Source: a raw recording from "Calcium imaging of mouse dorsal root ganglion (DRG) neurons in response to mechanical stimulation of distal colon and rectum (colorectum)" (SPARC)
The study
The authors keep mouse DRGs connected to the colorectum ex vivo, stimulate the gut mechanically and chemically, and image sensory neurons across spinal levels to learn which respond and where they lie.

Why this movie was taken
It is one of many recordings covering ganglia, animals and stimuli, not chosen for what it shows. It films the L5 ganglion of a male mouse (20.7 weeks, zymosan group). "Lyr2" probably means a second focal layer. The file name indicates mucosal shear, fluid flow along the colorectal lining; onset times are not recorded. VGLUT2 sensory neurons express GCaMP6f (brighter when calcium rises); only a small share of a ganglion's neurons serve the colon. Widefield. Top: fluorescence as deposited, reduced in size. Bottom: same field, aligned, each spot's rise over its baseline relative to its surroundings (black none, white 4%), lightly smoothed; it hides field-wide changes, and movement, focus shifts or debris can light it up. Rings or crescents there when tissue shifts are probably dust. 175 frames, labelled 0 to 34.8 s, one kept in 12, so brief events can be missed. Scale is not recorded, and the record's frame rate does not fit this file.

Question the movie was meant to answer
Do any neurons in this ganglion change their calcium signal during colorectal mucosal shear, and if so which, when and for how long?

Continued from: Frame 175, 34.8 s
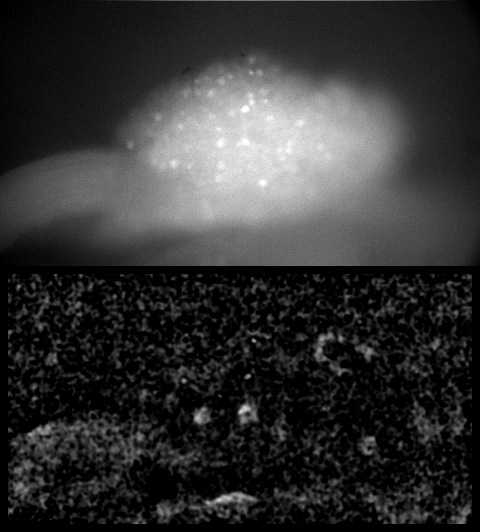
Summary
DRG neurons relay signals from peripheral endings to the spinal cord. In colorectal afferents, shear could depolarise mechanosensitive endings, and spikes reaching the soma would admit calcium that GCaMP6f reports. Here movement, more than calcium, shaped what the ganglion showed. Small pulls and tilts (5.0 to 6.2 s, then 6.8 to 11.2 s, with a partial recoil at 9.6 s) came before a large displacement at 11.4 to 11.6 s. The pull reached about three cell widths near 13.2 s, eased, then sprang back abruptly at 26.8 s and settled by about 28.8 s. While it was displaced, far-end somas gained contrast and some trunk-side cells blurred, consistent with tilt. Trunk-side neurons brightened together near 5.4 s, 10.2 s and 11.4 to 12.0 s; two did again at 27.4 to 28.0 s, all during movement. The diffuse trunk signal was not axonal: it fell at 3.0 to 4.4 s and returned at 27.6 s together with the empty bath, so it follows background light over the whole field.

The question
The movie answers this partly at best. No neuron can be identified as responding to shear, so no response time or duration can be given. The mid-ganglion patches are fixed marks in the optics: the same marks stay put while the tissue slides, and they recur in other recordings. The apex cell (dimmer from about 20.4 s, recovered by 22.6 s) only returned to a level that had come with the displacement. The trunk-side pair faded while a neighbour passed in and out of focus. In the quiet period from 28.8 to 34.8 s, no soma rose convincingly, although a 3% rise would have been seen. A missing response is not surprising here. In an earlier study with this kind of preparation, only 7 of 791 colorectal afferents lay in L5, and all seven were high-threshold muscular afferents, a class defined by distension and not shear [PMC6513768]. Unknown shear timing, one focal layer, skipped frames and movement still leave room for missed responses.

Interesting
1. The ganglion was pulled repeatedly, held, then released. In this ganglion's distension recording at the same layer it is drawn toward the trunk in four growing steps and returns after each, so gut loading probably reaches it through the nerve. The other shear recording of this ganglion also shows a held pull, released near 27 s, and the background dims before it and returns at its end. That makes the stimulus a likely cause, or handling around it. I am confident of the movement but only moderately of its source. Muscle contraction is less likely if nifedipine was in the bath, as in that earlier study [PMC6513768]. Flow and pressure records, and a slackened or anchored nerve, would separate these.

2. Trunk-side neurons brightened together during pulls, as the outermost cell beside them blurred. Refocusing is likelier, but stretch might excite their axons or somas. My confidence in true activation is low. A calcium-insensitive red reporter, volumetric imaging and controlled nudges would separate these, and tetrodotoxin would test whether sodium-channel-dependent spikes contribute.

3. The neuron beside the apex dimmed for about 2 s and recovered by 22.6 s, while other somas changed by less than 1%. It could be a pause in steady firing, or a local tilt or drifting particle at the thin edge; its loss during recoil makes my confidence in calcium low. Repeated, timed shear with the ganglion held still should reproduce a real response.

